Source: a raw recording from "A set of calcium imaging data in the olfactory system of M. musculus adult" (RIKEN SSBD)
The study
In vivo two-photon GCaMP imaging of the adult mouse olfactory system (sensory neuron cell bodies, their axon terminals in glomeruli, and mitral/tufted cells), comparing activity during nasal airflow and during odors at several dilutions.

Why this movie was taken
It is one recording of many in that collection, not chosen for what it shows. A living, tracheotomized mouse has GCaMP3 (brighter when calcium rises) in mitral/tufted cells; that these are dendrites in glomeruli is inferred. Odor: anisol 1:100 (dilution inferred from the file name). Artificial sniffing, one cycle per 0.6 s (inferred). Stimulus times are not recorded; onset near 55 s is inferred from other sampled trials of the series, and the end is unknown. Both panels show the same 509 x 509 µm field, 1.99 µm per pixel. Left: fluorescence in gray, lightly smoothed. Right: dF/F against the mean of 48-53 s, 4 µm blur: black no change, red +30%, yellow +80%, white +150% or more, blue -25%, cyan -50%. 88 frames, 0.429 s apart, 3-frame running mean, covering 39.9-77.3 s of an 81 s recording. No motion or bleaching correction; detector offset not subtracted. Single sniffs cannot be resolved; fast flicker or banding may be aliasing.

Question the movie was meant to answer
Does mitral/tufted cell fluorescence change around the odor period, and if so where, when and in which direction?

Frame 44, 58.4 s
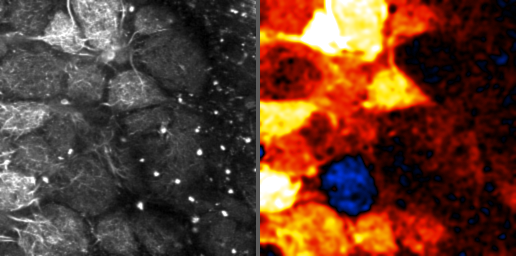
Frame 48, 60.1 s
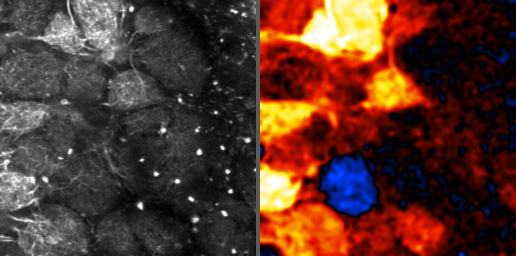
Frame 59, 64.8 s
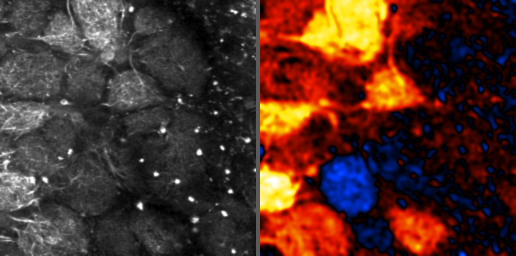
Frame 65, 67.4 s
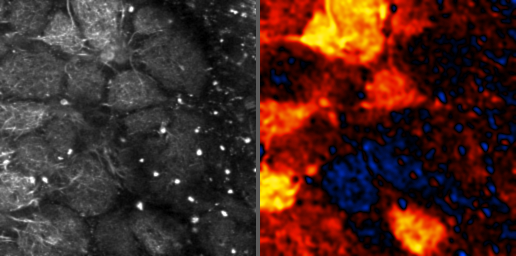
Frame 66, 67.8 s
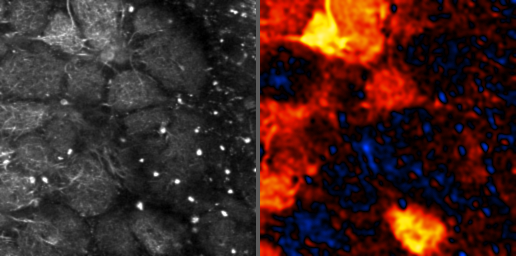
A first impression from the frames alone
One whole glomerulus is suppressed for about 10 s among excited neighbours and recovers before its strong neighbour visibly falls. Seen: its tufts stay near reference at odor onset, fall from about 57 s to roughly -15 to -19%, keep a sharp border, and are half recovered by 67.0 s while the adjacent edge responder has barely declined. The notes report a repeat of this in a second trial. Known: tufts of one glomerulus share one receptor's input, and suppression can come from receptor antagonism, terminal inhibition or local inhibition. Inference: recovery ahead of the neighbour argues against simple frame-by-frame inhibition by that neighbour and fits removal of an antagonist or return of sensory drive. Scattered light could hide the true onset, and slow GCaMP3 decay delays the neighbour's apparent fall.

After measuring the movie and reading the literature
Odor dims one glomerulus and flattens its rhythm
In both recordings examined of one field in one mouse, an odor that excites most glomeruli dims a single one by about a quarter and flattens the small rhythmic signal, probably sniff-driven, that it shows at rest, and both return when the odor response ends.

What cannot be tested here comes first: there is no terminal imaging, no clean-air or blank trial, no sniff trace and no drug, so the cause is open. The sample is one glomerulus in one field, in 2 of 2 trials.

The dip is real. Anisole excites most of the 13 regions measured, but one whole glomerulus darkens by 23% and 25% (16 and 18% in the offset-diluted colour panel). Its border is sharp, motion is under 0.4 pixel and it recovers. Haze from bright neighbours makes its exact depth and onset uncertain (-17 to -43% with four surrounds).

The timing argument fails. The glomerulus has regained its light by the raw frame near 67.4 s, when the edge neighbour has lost only 11-14%. Yet all 6 excited glomeruli that decline at odor end are already falling at that frame, one touching neighbour by 35-80%. Calcium-indicator light decays slowly, so release from neighbour inhibition and return of sensory drive look alike at 0.43 s per frame. The reader's preferred idea remains possible, but this evidence does not favour it.

A better clue is the resting rhythm. The glomerulus flickers at 0.66 Hz, where a 0.6 s sniff should appear when undersampled, by 3.3% before, 0.7-0.8% during and 3.9-4.0% after odor in both trials. No equal window outside odor comes close, and other glomeruli flicker by 5-9% during odor. Centre and rim agree, and image motion at this frequency is below 0.01 pixel. Against this, one haze correction of four leaves 2.0-2.3% flicker in odor, so the loss may be nearer half; and a breathing or pulse rate near 3 Hz would alias to the same place.

Could processing have produced it? The running mean shrinks sniff-rate flicker about fivefold, equally at all times, and aliasing hides its true rate, so neither makes it vanish only in odor. The mean blurs the offset order, which I undid by differencing. Gray offset changes percentages, not direction. The excerpt omits the first 40 s.

I infer that odor removes ongoing sniff-locked excitation (about 70%). Whether it acts on receptor, terminal or bulb inhibition is unresolved. The nearest opened paper, PMC8059884, already shows suppressed glomeruli, usually with suppressed glutamate input; PMC11908152 shows them among excited ones. What may be new is the joint loss of mean and resting rhythm, but the presumed source paper and the main sensory-neuron inhibition paper were not readable. I score it a new case of a known kind.

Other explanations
1. Inhibition of mitral/tufted or external tufted cells within the bulb, about 40%. For: many excited neighbours, slow development over 2-5 s, all 6 declining neighbours already falling when it recovers. Against: nothing decisive; GCaMP3 decay and 0.43 s frames mean order cannot exclude it.
2. Receptor-level suppression by anisole, about 35%, or presynaptic terminal inhibition, about 10%. For: mean and rhythm fall together over the whole disc; PMC8059884 finds suppressed calcium usually with suppressed glutamate. Against: not tested here; most of the suppressive pairs in that paper are from awake mice.
3. Tonic or saturated input without modulation, about 5%. Against: the mean falls below baseline.
4. Motion, focus, bleaching, blood or haze making the dip, about 5%. Against: sharp border, return, repeat, small shift. Haze is additive and positive here, so it hides the dip rather than making it.
5. Rhythm loss produced by out-of-phase haze from excited neighbours, about 15-20% as a substantial contributor. For: one gap correction restores about 2%. Against: three other surrounds do not; neither does the centre-to-rim comparison show a gradient; it would have to cancel in both trials.
6. Fit noise, under 5% (all windows).

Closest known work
Nearest: PMC8059884 (opened). Same: odor suppresses M/T calcium of whole glomeruli below baseline; usually with suppressed glutamate; lists receptor inhibition, OSN adaptation and lost external-tufted drive. Differs: rare in anesthetized mice (1.8% of pairs), no test of loss of a resting sniff rhythm in the passages read.
PMC11908152 (opened): 14% of classified M/T glomeruli are suppressed more with concentration, among excited ones; attributed to bulb inhibition. Differs: no rhythm test in the passages read.
PMC6597857 (opened): suppression is detectable only with baseline activity; some superficial tufted cells respond to clean-air inhalation. Differs: single cells, slow inhalation.
PMC13116878 (opened): basal glomerular activity depends partly on airflow and allows graded decreases. Differs: no odor abolition of rhythm.
PMC7335155 (opened): receptor antagonism in sensory neurons. Differs: mixtures, no M/T.
PMC12506969 (opened): cites glomerulus-specific sniff-induced mechanosensory oscillation. PMC4219419: opened, searched words not found.
Not opened: Iwata 2017, Inagaki 2020, Economo 2016; PMC6596515 not available. These are likely places for the same effect.
Left as new, if unopened papers lack it: joint loss of mean and resting rhythm in one suppressed glomerulus.

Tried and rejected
Early dip at 54.9 s (-7.7, -9.6%) as an odor effect: rejected, the baseline rhythm alone reaches -8% in the main movie. Recovery order as evidence against neighbour inhibition: rejected, 6 of 6 declining neighbours were already falling. Detrended SD as a rhythm measure: replaced by a fit at the predicted alias. Motion as source of the rhythm: rejected, under 0.01 px. A duplicated clip: rejected by the common phase displacement. Rhythm loss as a general rule for below-baseline glomeruli: not claimed. It fits lower-left after odor (2.5 to 1.4, 2.4 to 1.1%) and upper-right weakly (1.0 to 0.8, 1.1 to 0.5%), but the transient responder, below baseline late in odor, had little rhythm to lose (0.7 to 0.9, 0.6 to 0.2%). Full deconvolution: not done, unreliable on 8-bit running averages.

